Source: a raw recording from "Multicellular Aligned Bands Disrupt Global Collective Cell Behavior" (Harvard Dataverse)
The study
The authors confine cells to small printed circles of collagen on a soft gel and study how the group behaves over days in culture. The cells are primary pig aortic valve interstitial cells (type inferred from the paper; files are unlabelled).

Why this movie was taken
It is one of a series of untreated islands, each imaged about daily on culture days 1-4, to record many islands under standard conditions (DMEM, 10% FBS). The file name gives sample 5, island 1; islands N-1 and N-2 are crops from one camera field. The island is nominally 400 µm across, on a ~20 kPa polyacrylamide gel. Grey is 10x phase contrast, with no fluorescent marker shown; about 1 µm per pixel (inferred). Four frames: 0, 27.5, 50.8 and 80.1 h, with 0 h about 24 h after seeding. Per the paper, medium was changed every 48 h and a caspase dye (not shown) was added before imaging. The island was relocated and cropped each day, so position, focus and contrast vary; black margins lie outside the camera field. Background was evened out. Single cells cannot be followed between frames.

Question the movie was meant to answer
How are the cells on a confined circular island arranged, and does this change over days in culture?

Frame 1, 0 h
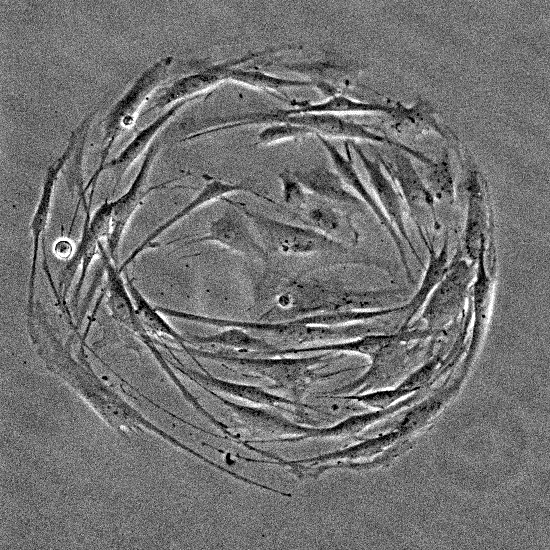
Valve interstitial cells are the fibroblast-like cells that maintain the matrix of aortic valve leaflets. In other work, gels as stiff as fibrotic valve (about 13 kPa) push pig cells of this type toward a contractile myofibroblast state [PMC9472021]. Here their integrins can grip only the printed collagen, while the bare polyacrylamide around it resists attachment. Such cells normally pull on the gel and on each other through actomyosin, and the edge of the collagen limits where they can spread. The experiment asks how such a group arranges itself and whether that order lasts over days of crowding and contraction.

About a day after seeding, the cells have attached, spread and already outlined the circle. Long spindle cells overlap along the rim and bend with it, probably because lying along the edge lets them stay elongated without leaving the collagen. In the lower half a band of cells runs across the island like chords, so the cell directions bend sharply at both ends of this band, about halfway from centre to rim; on the left flank processes cross at steep angles. The middle is sparser, with flat, broadly spread cells, faint outlines and apparently open collagen. Its cells share the band's direction only weakly, so a future axis is hinted at rather than established. One rounded, bright-haloed cell near the left rim could be dividing, poorly attached or dying; phase contrast alone cannot tell. No contractile or death marker is shown, so tension and viability are not measured here.

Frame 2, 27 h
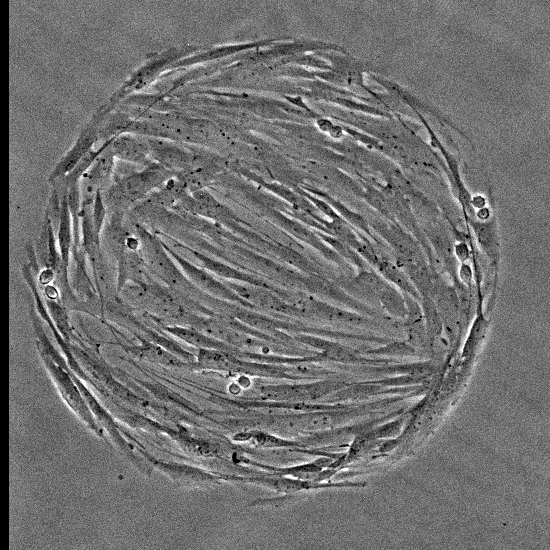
The valve cells have filled the open centre and become a nearly continuous, aligned sheet. Division probably drove much of this: five pairs of small rounded cells sit around the rim and in the interior, as expected of daughters finishing mitosis and not yet respread, though phase contrast cannot exclude some dying cells. Further spreading and late attachment may also have contributed.

Crowding seems to have spread order inward. Elongated neighbours pack best side by side, so the flat, loosely ordered central cells have given way to narrow spindles sharing one diagonal axis (orientation order in the inner island rises from about 0.6 to 0.9, where 1 is perfect), while the rim cells still follow the edge. These two directions cannot match everywhere. On the left flank, cells running along the rim meet the interior band at a steep angle beside a disordered patch, and the field bends sharply again on the opposite side. Together they form a pair of half-turn orientation defects, as reported for other spindle cells in small discs [PMC8767198]. They lie about 0.6 and 0.8 of the way to the rim, farther out than the matching bends a day earlier, so the straight interior domain has widened. The island keeps roughly its earlier outline, with no visible collapse or detachment.

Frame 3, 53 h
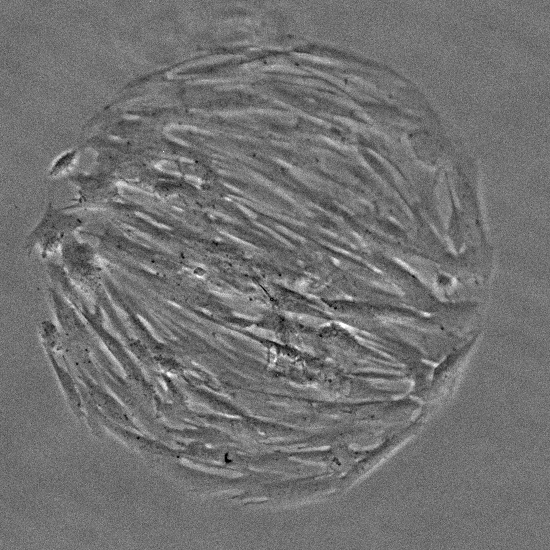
The valve cells have settled into a more coherent, two-ended pattern, with the diagonal interior band now reaching the rim on both sides. Interior order is nearly complete (about 0.97) and the axis has kept its direction. On the left flank, most of the rim-following cells that met this band at a steep angle are gone or reoriented, and spindles fan out from a small site at the edge. Cells also converge on the opposite flank, while those along the top and bottom still follow the curve. Both orientation defects have therefore moved outward, the left one to about 0.85 of the radius and the other almost to the margin, as neighbours aligned and edge-following gave way at the two ends.

At the left site the margin is now notched, with a concave strand of cell and a dark granular clump beside it, and a bright, partly rounded cell sits on the rim just above. Cells pulling inward along the shared axis could have peeled or thinned the edge here, but local death or piling-up is also possible. Dark granular patches also lie on the aligned cells in the lower middle of the island; overlapping cells, debris or secreted matrix could each produce them.

None of the rounded pairs remains, consistent with completed divisions and perhaps slower proliferation with crowding, though one daily snapshot cannot establish a rate.

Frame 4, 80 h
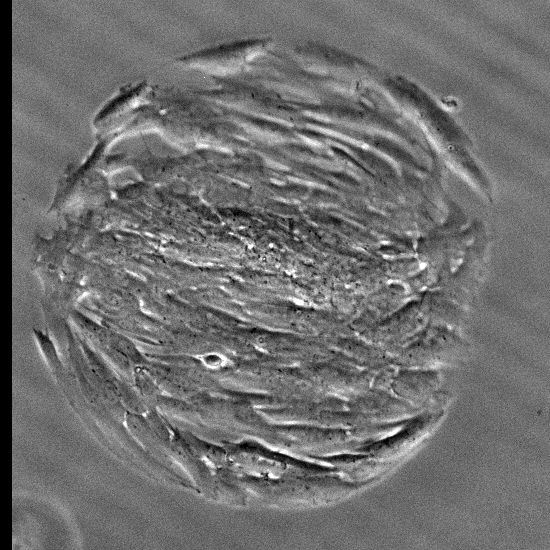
The valve cells keep their two-ended arrangement, but the tissue's margin is breaking up and its middle is coarser. The interior still shares one axis across the island (order about 0.95), some 8 degrees flatter than before. The flattening is strongest near the two ends of the axis and slight along the top, bottom and centre, so a simple rotation at relocation does not explain all of it and some local reorientation is likely. Central spindles have shorter, less distinct outlines, and the granular texture, patchy before, now spreads along the central band, probably from crowding, overlap and debris or secreted matrix, though focus could add to this.

Separation between rim and interior is clearer: thick spindles hug the upper and lower-left margins with breaks between them, and at the upper left a smooth concave border surrounds a nearly featureless patch, either bare collagen or a very thin cell. Bundles under tension commonly bow this way, so contraction may be opening gaps, but local cell loss would also fit. A taut cell now lines the margin near the earlier left notch, so that site has not simply kept peeling. At the opposite end the rim spindle that had closed the margin is no longer seen, and the ragged cell edge lies about 20 µm inside the circle, as if the ends of the axis are pulling in or losing cells. Some cells there also cross the main axis. The island remains largely attached; one haloed interior cell has an uncertain fate.

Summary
Valve interstitial cells grip the printed collagen but not the bare gel, so the pattern edge limits their spreading and contact with neighbours guides their direction. At 0 h, spindle cells already trace the rim, with a chord-like band across the lower half and a sparse centre of flat cells only weakly sharing its direction. By 27 h the cells have nearly filled the circle, probably through division (five rounded pairs are present) plus spreading. Crowded interior spindles share a diagonal axis that conflicts with the rim-following cells on both flanks, giving a pair of orientation defects. By 53 h both defects have moved out to or near the rim, the axis spans the island, and cells fan from a notched, granular site on the left. At 80 h the two-ended order persists with a flatter axis, a granular centre, thick rim spindles, a concave-bordered gap at the upper left and ragged axis ends; at the right end the cell edge has withdrawn about 20 µm. Actomyosin pulling could explain the notch, gap and withdrawal, but tension was not measured and local cell loss fits too. The island stays largely attached.

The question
This movie answers it partly. The cells are arranged along the edge at the rim and along one shared axis inside, with disturbed orientation where the two directions meet. Orientation order in the inner island (1 is perfect) goes from about 0.57 at 0 h to 0.88 at 27 h, 0.97 at 53 h and 0.95 at 80 h, so most of the gain comes as the sparse centre fills. Meanwhile the rim becomes less strictly edge-following as the axis breaks through to it. The axis flattens by some 8 degrees at the last visit, mostly near its ends; rotation at relocation may contribute but does not explain all of it. Three other untreated islands on the same days also reached strong interior order (about 0.95) by 53 h along differing axes, though their starting order varied widely. Four islands at daily intervals still cannot show how individual cells moved, or whether contraction drove the change.

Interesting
1. At 27 h, four of five rounded pairs lie within about 11 degrees of the neighbouring spindles; a lower interior pair is about 50 degrees off. Alignment may guide division and so be passed to daughters. Confidence is low: five pairs, and mitosis is inferred from shape. Test with nuclear-labelled time-lapse, comparing spindle angle with local orientation.

2. The left end of the axis is notched and granular at 53 h, and both ends are ragged at 80 h, with the right one drawn inward. Other untreated islands also have ragged or notched axis ends at 80 h. Orientation conflict may concentrate stress, cell loss or piling-up; in other cell layers, defects are linked to cell death and extrusion [PMC8767198]. The co-location is fairly clear, the cause uncertain. Test with traction microscopy, the caspase dye and myosin inhibition, mapped onto orientation across many islands.

3. Granular patches appear in the lower middle by 53 h and the central band is granular by 80 h, when some cells near its right end cross the main axis. This could mean layering, matrix deposition or debris. Myoblast sheets form crossed layers at stationary defects, helped by secreted matrix [PMC10019763], but confidence here is low because focus and contrast vary. Test with confocal stacks of nuclei, actin and newly made collagen.

